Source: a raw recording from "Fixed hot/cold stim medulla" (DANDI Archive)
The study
The authors image live larval zebrafish while the water flowing past them is warmed and cooled, and ask how neurons of the medulla represent hot and cold. Optical planes are recorded one after another, each during its own run of the same temperature sequence.

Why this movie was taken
It is one plane (index 11) of many, from fish 71, 6 days post fertilisation, nac -/-; Elavl3-H2B:GCaMP6s. It was not chosen for what it shows and may be uneventful. The plane is aimed at the medulla, but neighbouring regions may be included. The indicator sits in neuronal nuclei: each small spot is a nucleus, brighter when its neuron is active. One grey panel, 0-1068 s, 171 frames, each a 6.3 s average (15 raw frames), so faster events are blurred; 0.893 µm pixels, lightly smoothed, fixed contrast. Speckle is photon noise; focus can drift; no motion or bleaching correction; orientation may be rotated or mirrored. Approximate temperatures: 25 °C at start; cooling 45-92 s (to 21.3); warming 92-117 (24.0), 148-175 (27.8), 206-225 s (30.7); cooling 323-433 s (21.9), drifting to 20.0 by 512; warming 512-563 (23.9), 636-665 s (28.8), drifting to 30.2 by 752; cooling 752-827 (26.1), 888-946 s (20.8); warming 993-1025 s (26.2).

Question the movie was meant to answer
Does the fluorescence of nuclei in this plane change with water temperature, and if so which nuclei, when and in which direction?

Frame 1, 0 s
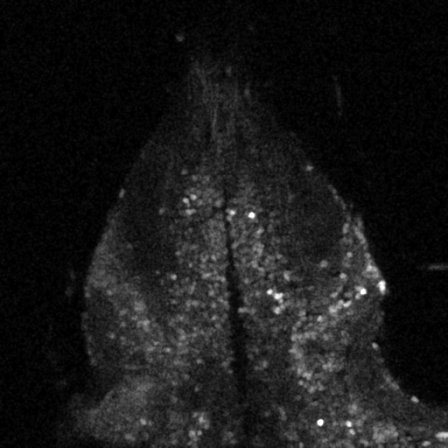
The hindbrain of a live 6-day larva is at rest in water near 25 °C, before any imposed change. Its neurons carry GCaMP6s in their nuclei, so each spot reports nuclear calcium, which rises when the neuron fires and lags its spikes by seconds. Densely packed nuclei flank a dark midline cleft, probably ventricular, while the dark lateral areas with few nuclei are probably neuropil, where axons and dendrites meet. The tissue narrows to a faintly streaked end that is probably caudal, where the medulla meets the spinal cord.

From other work, trigeminal and other somatosensory neurons detect skin temperature and excite hindbrain circuits, where some cells follow heat level and others respond to its change; these circuits help adjust swimming. The warming and cooling sequence will test whether neurons here signal warm, cold or the direction of change.

Most nuclei are dim now. A few stand out beside the narrow end of the cleft, in a cluster farther along on one side, and along that side's lateral band. They may be spontaneously active, or simply rich in indicator; one frame cannot separate these. That side's greater brightness may reflect a tilted plane rather than lateralised activity.

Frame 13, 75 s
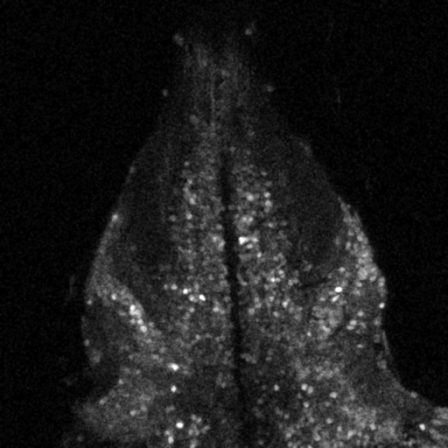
A small set of neurons becomes more active as the water cools, while most of the hindbrain stays steady. The large difference from 0 s is not a cooling response: by 13 s, well before cooling began at 45 s, the whole pattern of nuclei had changed, so the tissue probably shifted through focus. The plane is similar from 25 s on, and the two lateral bands now look more alike, which supports the earlier suspicion of tilt.

Against 25 s, a few nuclei in both lateral bands are brighter from 50 s. A small paramedian group and one nucleus farther rostral, both on the dimmer side of 0 s, stand out at 63-75 s. These are candidate cold- or cooling-responsive cells, perhaps driven by somatosensory input, though spontaneous firing, swimming or slight drift could also explain them. The bright pair beside the cleft was already lit at 25 s, so cooling did not recruit it. Rewarming after 92 s will test the candidates.

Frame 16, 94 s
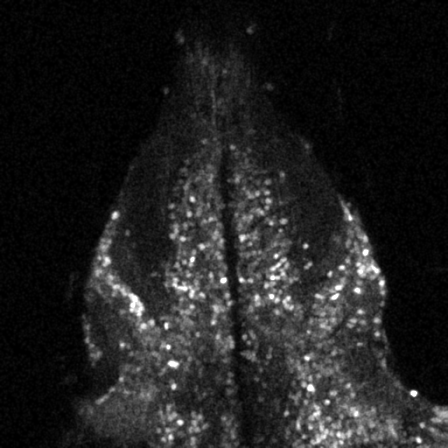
Late in cooling, a large part of the hindbrain becomes active together. From 82 to 94 s, nuclei brighten along both paramedian columns, both lateral bands and the rostral clusters, and the number of clearly bright nuclei more than triples against 75 s. The pattern of dark gaps and neuropil outlines barely changes between these frames, far less than in the shift before 13 s, so rising calcium explains most of this better than new cells entering focus. Some slow drift may contribute. Because the surge comes near the end of the ramp, around 22 °C, it could be a delayed response to cooling or an arousal or swimming state triggered by it; this frame cannot separate them. Rewarming began only 2 s ago, too late to explain a rise under way by 82-88 s.

The clearest single cells are two nuclei that face each other across the rostral part of the cleft. One lights up at 82 s and the other by 88 s, while their neighbours keep their arrangement, so they are good candidates for cooling-driven firing. The rostral candidate stays bright throughout, having been dark before about 50 s, which favours activity over mere richness in indicator. One bright nucleus of the paramedian group dims by 82 s, while the water is still cooling, which weakens that candidate.

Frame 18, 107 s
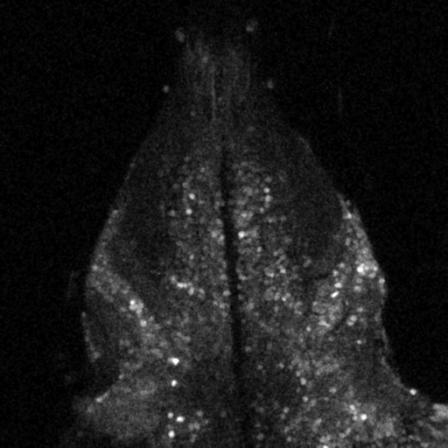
The hindbrain loses its widespread brightness as rewarming takes hold, mostly through falling nuclear calcium. At 101 s many of the same nuclei are still recognisable in both paramedian columns, both lateral bands and the rostral clusters, only dimmer, and the dark gaps between them hardly change from frame to frame. That suits calcium clearing after a shared burst of firing, since nuclear GCaMP6s decays over seconds. The burst could have been a response to late cooling, ended by rewarming, or a bout of swimming or arousal that simply ran its course. By 107 s a slight displacement has begun, so the last part of the loss may include some refocusing.

The two nuclei facing each other across the cleft, which lit up at 82-88 s, dim at 101 s and have almost sunk into their neighbours by 107 s. This is consistent with cooling-linked firing that ends on rewarming. The rostral candidate stays bright about 15 s into warming, which weakens, without ruling out, a role tied strictly to falling temperature; slow decay or a cold-level response would also fit. A repeat during later cooling would separate these readings.

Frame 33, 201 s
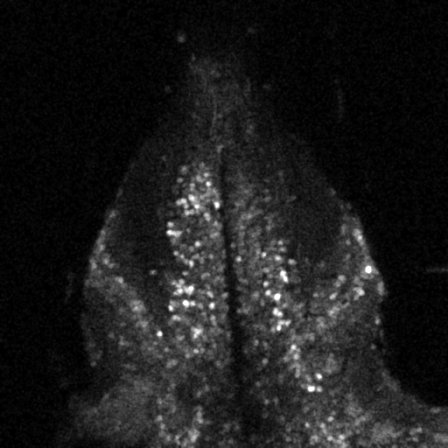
A string of neurons at the lateral edge of one paramedian column becomes strongly active during warming toward 27.8 °C. Warming from 92 s had already moved the tissue: between 107 and 113 s the layer seen at 0 s, with a ring of nuclei, came back into focus, taking the rostral candidate out of the plane. An elongated nucleus at the caudal end of the string lights up by 157-163 s, and its neighbours join by 182 s, while nearby borders hold, so rising calcium is likelier than refocusing. On the same side, a nucleus at the outer edge of the lateral band brightens between 163 and 170 s, near 27 °C, and stays bright at 201 s. The string thins at 195 s but its elongated nucleus persists, suggesting sustained warm-driven firing in a few cells.

One cell behaves oppositely. A nucleus near the caudal end of the cleft, bright since 113 s, fades between 176 and 188 s as the water reaches 28 °C, while its neighbours remain recognisable. It is a candidate neuron suppressed by heat.

Between 195 and 201 s, at steady temperature, the opposite column lights up along much of its length. This probably reflects swimming or a turning-related state: in other larvae, left and right populations of the anterior hindbrain alternate spontaneously (PMC4841782). Altered borders mean movement contributes.

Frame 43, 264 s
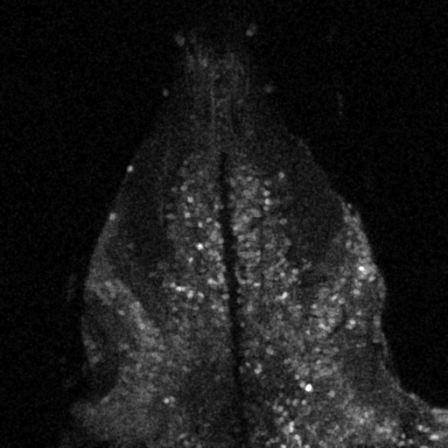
The broad surge in the column across the midline was a brief burst of population activity. Most of its nuclei have fallen back by 207 s, in a single frame, as the next warming only begins, while the midline and main neuropil borders hold, so calcium clearing probably explains much of it. A second, weaker burst in the same column appears at 226 s, as warming to 30.7 °C ends, and is gone by 232 s. Brief bursts like these fit swimming or arousal better than heat-level coding, although repeated warming may favour such a state. The opposite column shows no matching rise that would support left-right alternation.

A few cells instead follow the heat itself. The nucleus at the outer edge of the lateral band stays bright through 251 s, and the elongated nucleus of the string stays brighter than before warming, with fluctuations after 220 s. The rest of the string thins and flickers, so most of it probably adapts or follows behaviour. The nucleus near the caudal end of the cleft remains dark through 251 s, as a neuron suppressed by heat would.

Between 251 and 258 s, about 30 s after warming ended, the tissue shifts again: the ring disappears, new edge cells appear, and neuropil borders change. The nuclei newly bright by 264 s therefore cannot be counted as recruited by heat.

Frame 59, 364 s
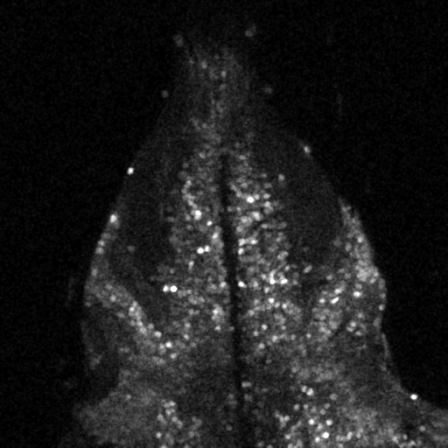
Cooling recruits a widespread population of hindbrain neurons, beginning with a few cells beside the cleft. While the water stays hot, from 264 to 314 s, the same nuclei keep nearly the same brightness, so sustained heat drives no new recruitment here.

At 333 s, about 10 s into cooling, a nucleus bordering the cleft brightens sharply while its neighbours keep their arrangement; its partner across the cleft follows by 346 s, and both are bright to 364 s. These are the two nuclei that lit up late in the first cooling, so the response repeats in the same cells, perhaps through somatosensory input. By 364 s, at about 27 °C, both columns hold several times as many bright nuclei as at 320 s, and the lateral bands begin to fill.

The tissue drifts slowly meanwhile: the cell-poor area beside the rostral cleft expands and neuropil outlines change a little. No single abrupt shift accompanies the brightening, however, and caudal nuclei light up beside midline fibres, so they are probably active rather than newly in focus. Temperature-linked drift makes an exact count of cooling-responsive cells unreliable, but the pair flanking the cleft is a strong candidate.

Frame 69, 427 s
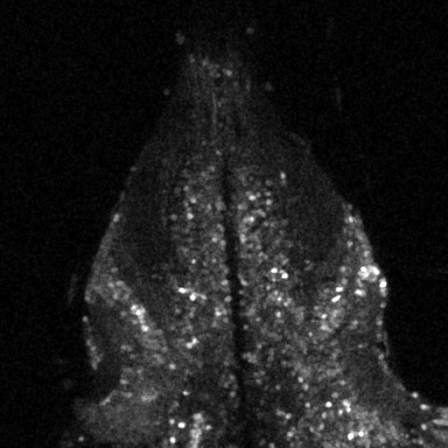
Late in cooling, hindbrain activity comes in surges rather than as a steady rise. Both columns stay richly lit through 389 s, dim at 408 s, light up again at 415 s and are dim by 421-427 s. Caudal nuclei flash on the same schedule, but the midline fibres beside them stay visible throughout and the dark tissue outlines do not jump between 408, 415 and 421 s, so the neurons themselves are turning on and off together. Such synchrony fits repeated arousal or swimming attempts, or waves of cooling-driven firing. Slow drift over the whole 383-427 s interval also exchanges some cells.

Near the lateral edge of one column, a bright pair fades by 402 s as a neighbouring string appears, which that drift could explain.

The cooling candidate bordering the cleft weakens at 389-402 s, recovers with the surge at 415 s, and fades by 427 s; its partner across the cleft stays bright through 415 s and then fades too. Both therefore take part in the shared surges and decline as the ramp ends. The small group lateral to the cleft remains bright, as do clusters in both lateral bands. These are better candidates for sustained cold activity, though indicator-rich nuclei would look similar.

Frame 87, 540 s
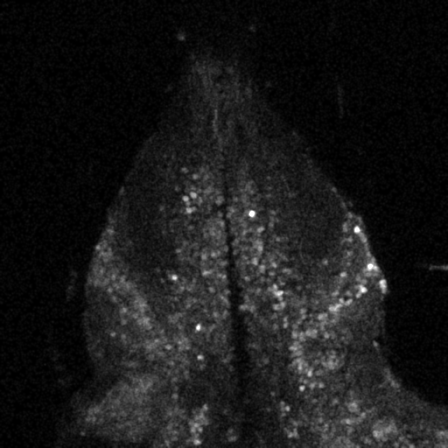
Cold persists and slowly deepens, and the hindbrain answers with one broad but brief surge. At 452 s nuclei in both columns, the lateral bands and the caudal end brighten together, about doubling the number of bright cells, and most of the columns have dimmed by 459 s. A small displacement accompanies its start, as a swimming attempt might cause. The temperature is nearly steady, so arousal or attempted swimming is likelier than a thermal trigger.

The two nuclei flanking the cleft join the surge, then fade by 502-515 s as the water continues to cool toward 20 °C. They therefore do not follow cold level; they respond to falling temperature, adapt, or depend on behavioural state. The small group lateral to them fades by 503 s too.

A different nucleus bordering the cleft, about 38 µm farther caudal, brightens from 427 to 452 s and stays bright through 527 s. It occupies the place of one of the pair already bright at 25-101 s, and was dim in hot water at 264-327 s among well-matched neighbours. A neuron active at cool and moderate temperatures but quiet in heat would do this. A cluster in the lateral band across the midline behaves similarly.

Between 534 and 540 s, during rewarming, the tissue moves and a ring of nuclei returns. The simultaneous loss of bright cells therefore cannot be credited to warming silencing cold neurons.

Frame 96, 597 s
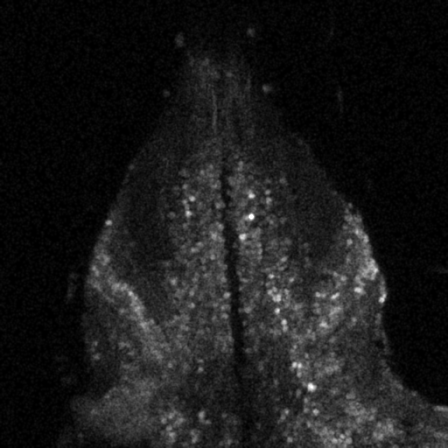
A brief population surge interrupts warming, and a few neurons at the lateral edge of one column then become active as warming ends near 23.9 °C. At 547 s nuclei brighten along both columns and at the caudal end; by 553 s most have fallen back while the ring of nuclei persists, so this was probably shared firing, as with arousal or attempted swimming. Two or three isolated nuclei, already bright at 540 s, fade with it.

The lateral-edge string is modest through 559 s, apart from a nucleus that is bright throughout. More of its nuclei light up from 565 s and the string is strongest at 591 s, while the ring and neuropil borders largely hold, so rising calcium is likelier than refocusing. Its nuclei lie where parts of the 170-201 s string lay, but the elongated nucleus that was bright then stays dark now, at about 24 °C, as a cell needing more heat would. The outer-edge nucleus of the lateral band is bright only briefly, around 540-547 s.

The bright nucleus near the caudal end of the cleft is the one that faded at 176-188 s. It is bright again throughout this cooler period, which supports suppression by heat.

By 597 s the ring blurs, the opposite lateral band sharpens and edge cells appear, so tissue movement could explain the string's dimming.

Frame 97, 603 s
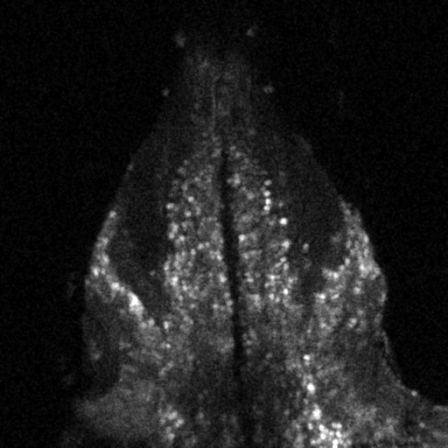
The hindbrain has moved in depth again, bringing a different layer of cells into the plane, so the sudden brightening of both columns cannot be counted as neuronal recruitment. Within 6 s, the dark neuropil becomes more sharply bounded, the lateral bands change shape, and new nuclei line the columns' lateral edges, while the midline cleft and body outline barely move. The water is at its plateau near 24 °C, about 40 s after warming ended. The tissue also left the ring-bearing layer about 30 s after the warmings that ended at 175 and 225 s, so this may be delayed thermal relaxation of the tissue or its mount. A swimming attempt against the mount is the other likely cause, and could itself add real firing.

The brightest nucleus near the cleft disappears abruptly, more likely leaving focus than falling silent, since its surroundings change too and nuclear calcium usually clears over several seconds. Another nucleus bordering the cleft and one in the rostral cluster stay bright. Lateral to them, a row of four nuclei lights up where fainter ones lay, so rising calcium there is possible but unproven.

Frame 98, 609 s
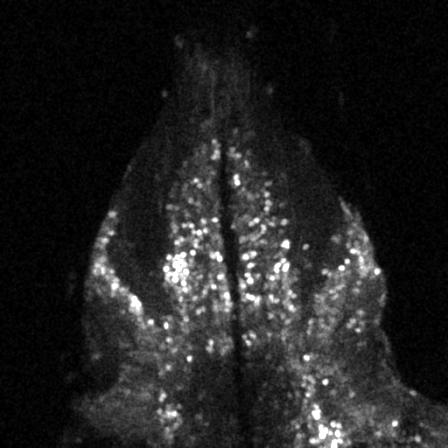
A large hindbrain population fires together here, with water steady near 24 °C, so temperature is an unlikely immediate trigger. Within 6 s, a tight group of a dozen or more nuclei at the lateral edge of one column becomes intensely bright, while nuclei along both sides of the cleft and in the opposite column light up too. The dark gaps, main neuropil borders and lateral bands hold between 603 and 609 s, and the row of four nuclei remains recognisable, so rising calcium explains the group far better than refocusing. Nuclei flanking the caudal end of the cleft light up as well, while the midline fibres beyond them stay in view, so the firing reaches toward the spinal cord.

Nuclear calcium lags firing, so this surge soon after the 603 s displacement fits a swimming attempt or arousal, although no tail movement is visible. A late consequence of the warming that ended 46 s earlier cannot be ruled out. The dense group has no equal across the midline, where bright nuclei are more scattered, perhaps reflecting a turn-biased motor state.

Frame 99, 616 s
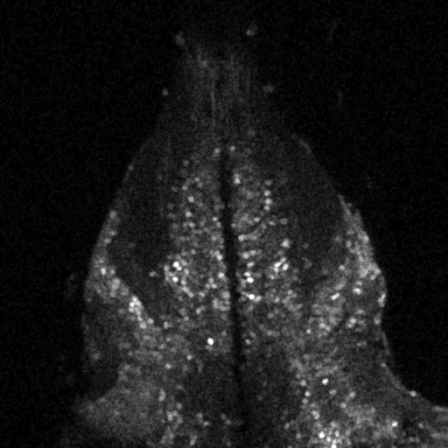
The burst of population activity is ending, with the water still near 24 °C. The dense group at the lateral edge of one column falls back within 6 s to two or three bright nuclei among dimmer neighbours. Across the midline, nuclei beside the cleft and a lateral trio also dim but keep their arrangement, as expected when nuclear calcium clears after shared firing. A burst this brief supports arousal or attempted swimming over a response that follows temperature level.

The dense group's loss is steep for nuclear GCaMP6s, so movement probably adds to it. The lateral bands exchange bright cells, an isolated nucleus appears in the neuropil beside the group, and an arc of nuclei now rims a dimmer core medial to it. The group's surviving nuclei keep their place, however, so the plane has moved only a little.

The row of four hardly changes as the burst fades, so it probably was not part of it. One nucleus farther rostral brightens against the general decline, through either its own firing or better focus.

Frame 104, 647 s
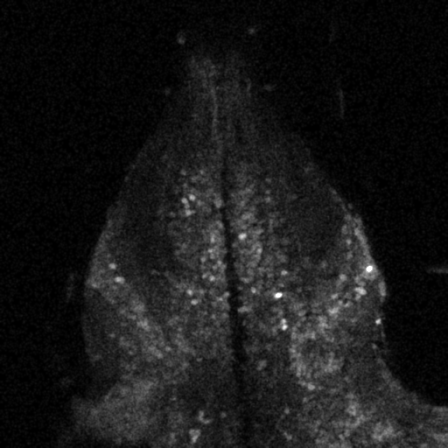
The population burst has ended before the next warming begins at 636 s, which again points to behaviour or arousal rather than temperature. By 622 s the dense lateral group and the lateral trio across the midline have sunk into their neighbours. A loss this fast probably includes some movement, but the row of four and much of the neuropil outline persist, so clearing calcium likely contributes.

Individual neurons then follow their own time courses while the plane holds fairly steady to 641 s. In the column that held the dense group, two adjacent nuclei are brightest near 628 s and fade by 641 s. Across the midline, a nucleus bordering the cleft climbs from 622 s to a peak at 635-641 s; its rise starts before warming, so heat did not trigger it.

By 647 s the tissue has shifted again: a ring of nuclei like that of 540 s returns around a neuropil core and the row of four fades. The newly bright nuclei near the ring and in that side's lateral band therefore cannot yet be called warm-responsive.

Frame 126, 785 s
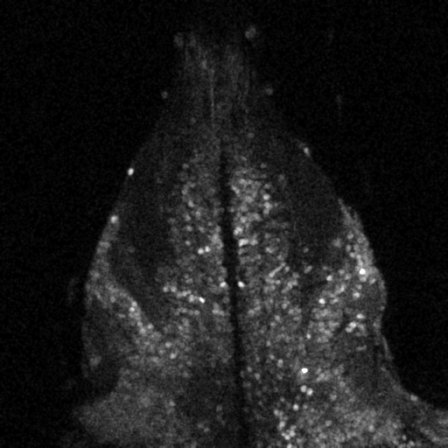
A few neurons stay active in hot water, and a different set lights up as cooling begins. From 647 to 710 s the ring layer holds. A nucleus at the outer edge of the lateral band is already bright at 647 s and remains so to 716 s; it lies where a nucleus was bright in the heat of 170-251 s but mostly dim at 24 °C. By 679 s, near 29 °C, the elongated nucleus of the lateral-edge string lights up in the same place as at 157-251 s. It stays bright to 710 s and dims only as the plane begins to shift. Both fit warm-level activity, although the elongated cell's late onset shows that temperature alone does not set it. The nucleus near the caudal end of the cleft, bright at 540-597 s, is dark throughout while its neighbours remain recognisable, again as if suppressed by heat. Slow drift within the layer remains a possible confound.

By 729-741 s, before cooling, the tissue has shifted: the ring dissolves and a row of nuclei appears across the midline. The row was also visible in hot water at 264 s, so it is not specific to cooling. By 785 s, about 33 s into cooling, the two nuclei flanking the cleft brighten while their neighbours hold. These are the same two that lit up in the first two coolings, which strengthens them as cooling-responsive cells. A pair in the row's column brightens with them.

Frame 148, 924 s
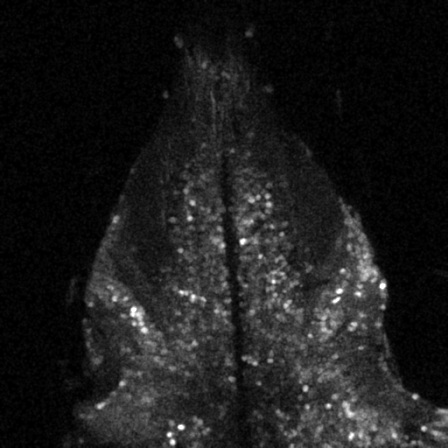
Cooling drives a broad, transient rise in hindbrain activity, which subsides once the temperature levels off. By 810 s the row, the pair in its column, the two nuclei flanking the cleft and many cells in both columns and at the caudal end are brighter than at 785 s. They keep their arrangement and the tissue outlines hold, so rising calcium explains most of it. Many fade by 842 s, soon after the end of cooling at 827 s, as neurons that respond to falling temperature, or adapt, would do. A weaker rise at 867-880 s, with the water drifting slowly near 25 °C, shows that other states also drive this population.

Renewed cooling from 888 s has not yet brought back the flanking nuclei by 924 s. Their neighbours are still well matched, so this is real silence rather than loss of focus: cooling does not drive them immediately every time.

A small cluster in the lateral band on the row's side strengthens from 854 s and is brightest at 904-924 s. A cluster in the same place was dim in hot water before 785 s and bright in the cold of 427-527 s, so it may follow cold level, although its rise began near 25 °C. A nucleus bordering the cleft on the other side stays bright throughout, having also been dim in the heat; its neighbour fades by 904 s.

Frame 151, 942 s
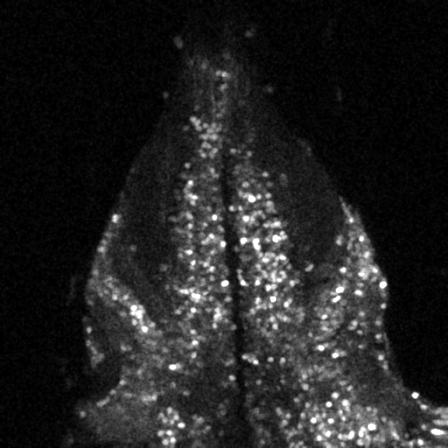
Late in cooling, the hindbrain enters another widespread rise in activity. Little changes until 930 s, about 42 s into cooling. By 936 s, near 21.5 °C, nuclei light up along both columns, in the lateral bands and at the caudal end, and by 942 s about three times as many are bright as at 930 s. The midline fibres beside the caudal nuclei stay visible and the dark tissue outlines change little from frame to frame, so rising calcium explains this better than refocusing. Many nuclei at the lateral edge of the column opposite the row brighten in an unchanged arrangement. Slight drift may add a few rostral nuclei and edge cells.

The two nuclei flanking the cleft, silent until 930 s, light up with the surge, as they did in the three earlier coolings. The rostral nucleus that first appeared at 63 s, also late in cooling, brightens in the same place. The row, the more caudal cleft-bordering nucleus and two elongated nuclei in that side's lateral band were already bright, so they are not recruited here.

Broad brightening thus came late in this cooling, as in the first. That recurrence suggests a delayed response to accumulated cold, perhaps through arousal or swimming; a similar surge near 24 °C shows that cold is not its only trigger.

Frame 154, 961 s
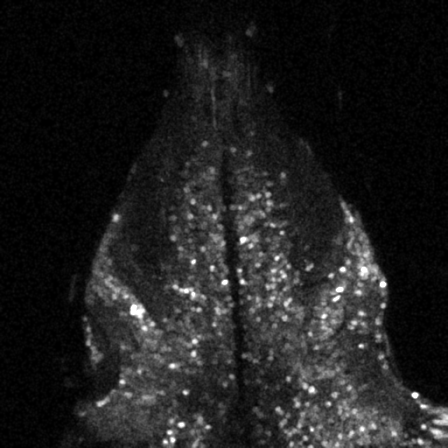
The late-cooling surge subsides as the temperature levels off near 20.8 °C, although the water stays cold. In the column opposite the row, nuclei are dimmer by 949 s and keep fading through 961 s in a largely unchanged arrangement, so clearing calcium probably contributes most. The lateral bands and the other column decline more slowly. Such a decline fits transient cooling responses, adaptation, or the end of an arousal or swimming state. It argues against a simple response to accumulated cold, which should not subside while the cold persists.

The caudal cluster fades too, while the midline fibres beside it remain as visible as during the surge, so these neurons probably fall quiet rather than leave focus. A small drift over the interval may remove or add a few cells, including one nucleus at that column's lateral edge by 949 s.

The two nuclei flanking the cleft stay bright to 961 s, outlasting the end of the ramp. The row and the small lateral-band cluster also remain bright while most cells fade. The cluster is still a candidate for sustained cold activity, but indicator-rich nuclei could look the same; warming from 993 s will test it.

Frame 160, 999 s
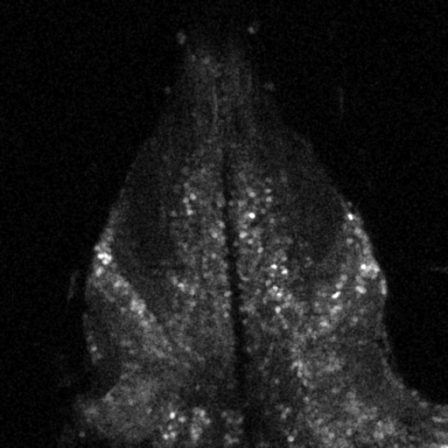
The hindbrain enters further broad, brief rises in activity while the water stays cold and steady near 20.5 °C, so a change in temperature at that moment cannot be their trigger. At 967 s, and again at 980 s with caudal nuclei joining, nuclei throughout both columns and lateral bands brighten in nearly the same arrangement. The tissue outlines are unchanged through both, which favours shared calcium, perhaps from arousal or attempted swimming in the cold. Much of the activity has faded by 986-993 s, before warming could act, so warming did not silence these cells. The surge that seemed to be ending at 961 s was therefore part of fluctuating activity.

The two nuclei flanking the cleft remain bright to about 980-986 s and fade by 993 s in steady cold, as they did at 502-515 s. They are thus linked to cooling and to surges, without tracking cold level.

By 999 s, 6 s into warming, the tissue begins to shift as it did in earlier warmings: the row blurs, and the bright lateral-band cluster gives way to another group farther caudal. The planned warming test of that cluster is therefore inconclusive, since its loss more likely reflects displacement than the switching off of a cold neuron.

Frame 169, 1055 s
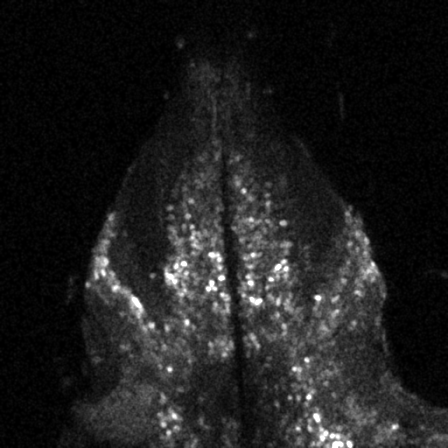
A short string of neurons at the lateral edge of the column on the ring's side becomes more active as warming ends. Warming brings back the ring layer by 1005 s. One or two of the string's nuclei are already bright from 1005 to 1018 s, dip at 1024 s, and by 1030-1043 s four or more are bright in a line while neighbours and ring hold, so rising calcium is likelier than refocusing. The string lies in the same place as those of 170-201, 591 and 647-716 s, and some nuclei can be matched. It is visible only when warming moves this layer into focus, and one of its nuclei was bright at 0 s, so its warm role remains uncertain. The elongated nucleus seen at 28 °C and above stays dark at 26 °C, as does the outer-edge nucleus after a brief flash at 1005 s, consistent with cells needing more heat. The nucleus near the caudal end of the cleft stays bright, as it was in mild warmth earlier.

By 1055 s, about 30 s after warming ends, both columns and the opposite lateral band light up intensely. The ring disappears and the nucleus near the cleft vanishes, so a new layer has entered focus. The same tight group at one column's lateral edge that fired at 609 s is bright again, so real firing contributes. A swimming attempt could both move the tissue and excite these neurons; delayed thermal relaxation is another cause of the shift.

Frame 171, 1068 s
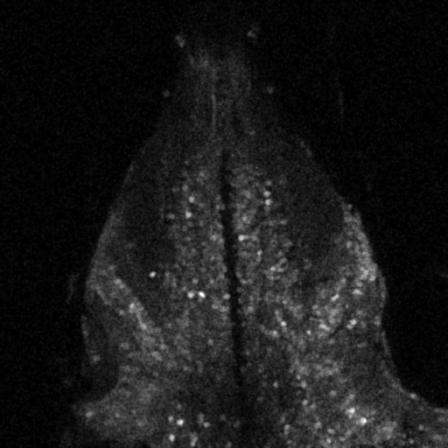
The surge of activity ends with the water steady near 26 °C, while the tissue continues to move, so no temperature change switches these cells off. At 1062 s, a tight group at one column's lateral edge and many nuclei flanking the cleft are dimmer but keep their arrangement, which favours clearing calcium after shared firing. That supports real excitation at 1055 s, perhaps from attempted swimming. The columns now closely resemble the fading burst at 616 s, down to the isolated nucleus in the neuropil, so the same neurons probably fired in both bursts.

By 1068 s the group has sunk into its neighbours. A pair of nuclei stands out rostral to it, in the same place as the pair that followed the earlier burst at 622-641 s. Neuropil borders and lateral bands change shape, so this step includes movement, as it did then. The isolated nucleus brightens as its neighbours fade, through its own firing or better focus. The burst thus repeats as a sequence, each time 30-46 s after warming ended, which could mean a delayed effect of warming, a motor state, or both.

The recording ends with several cells that repeat their behaviour across temperature cycles, but temperature-linked movement and surges at steady temperature leave their tuning unproven.

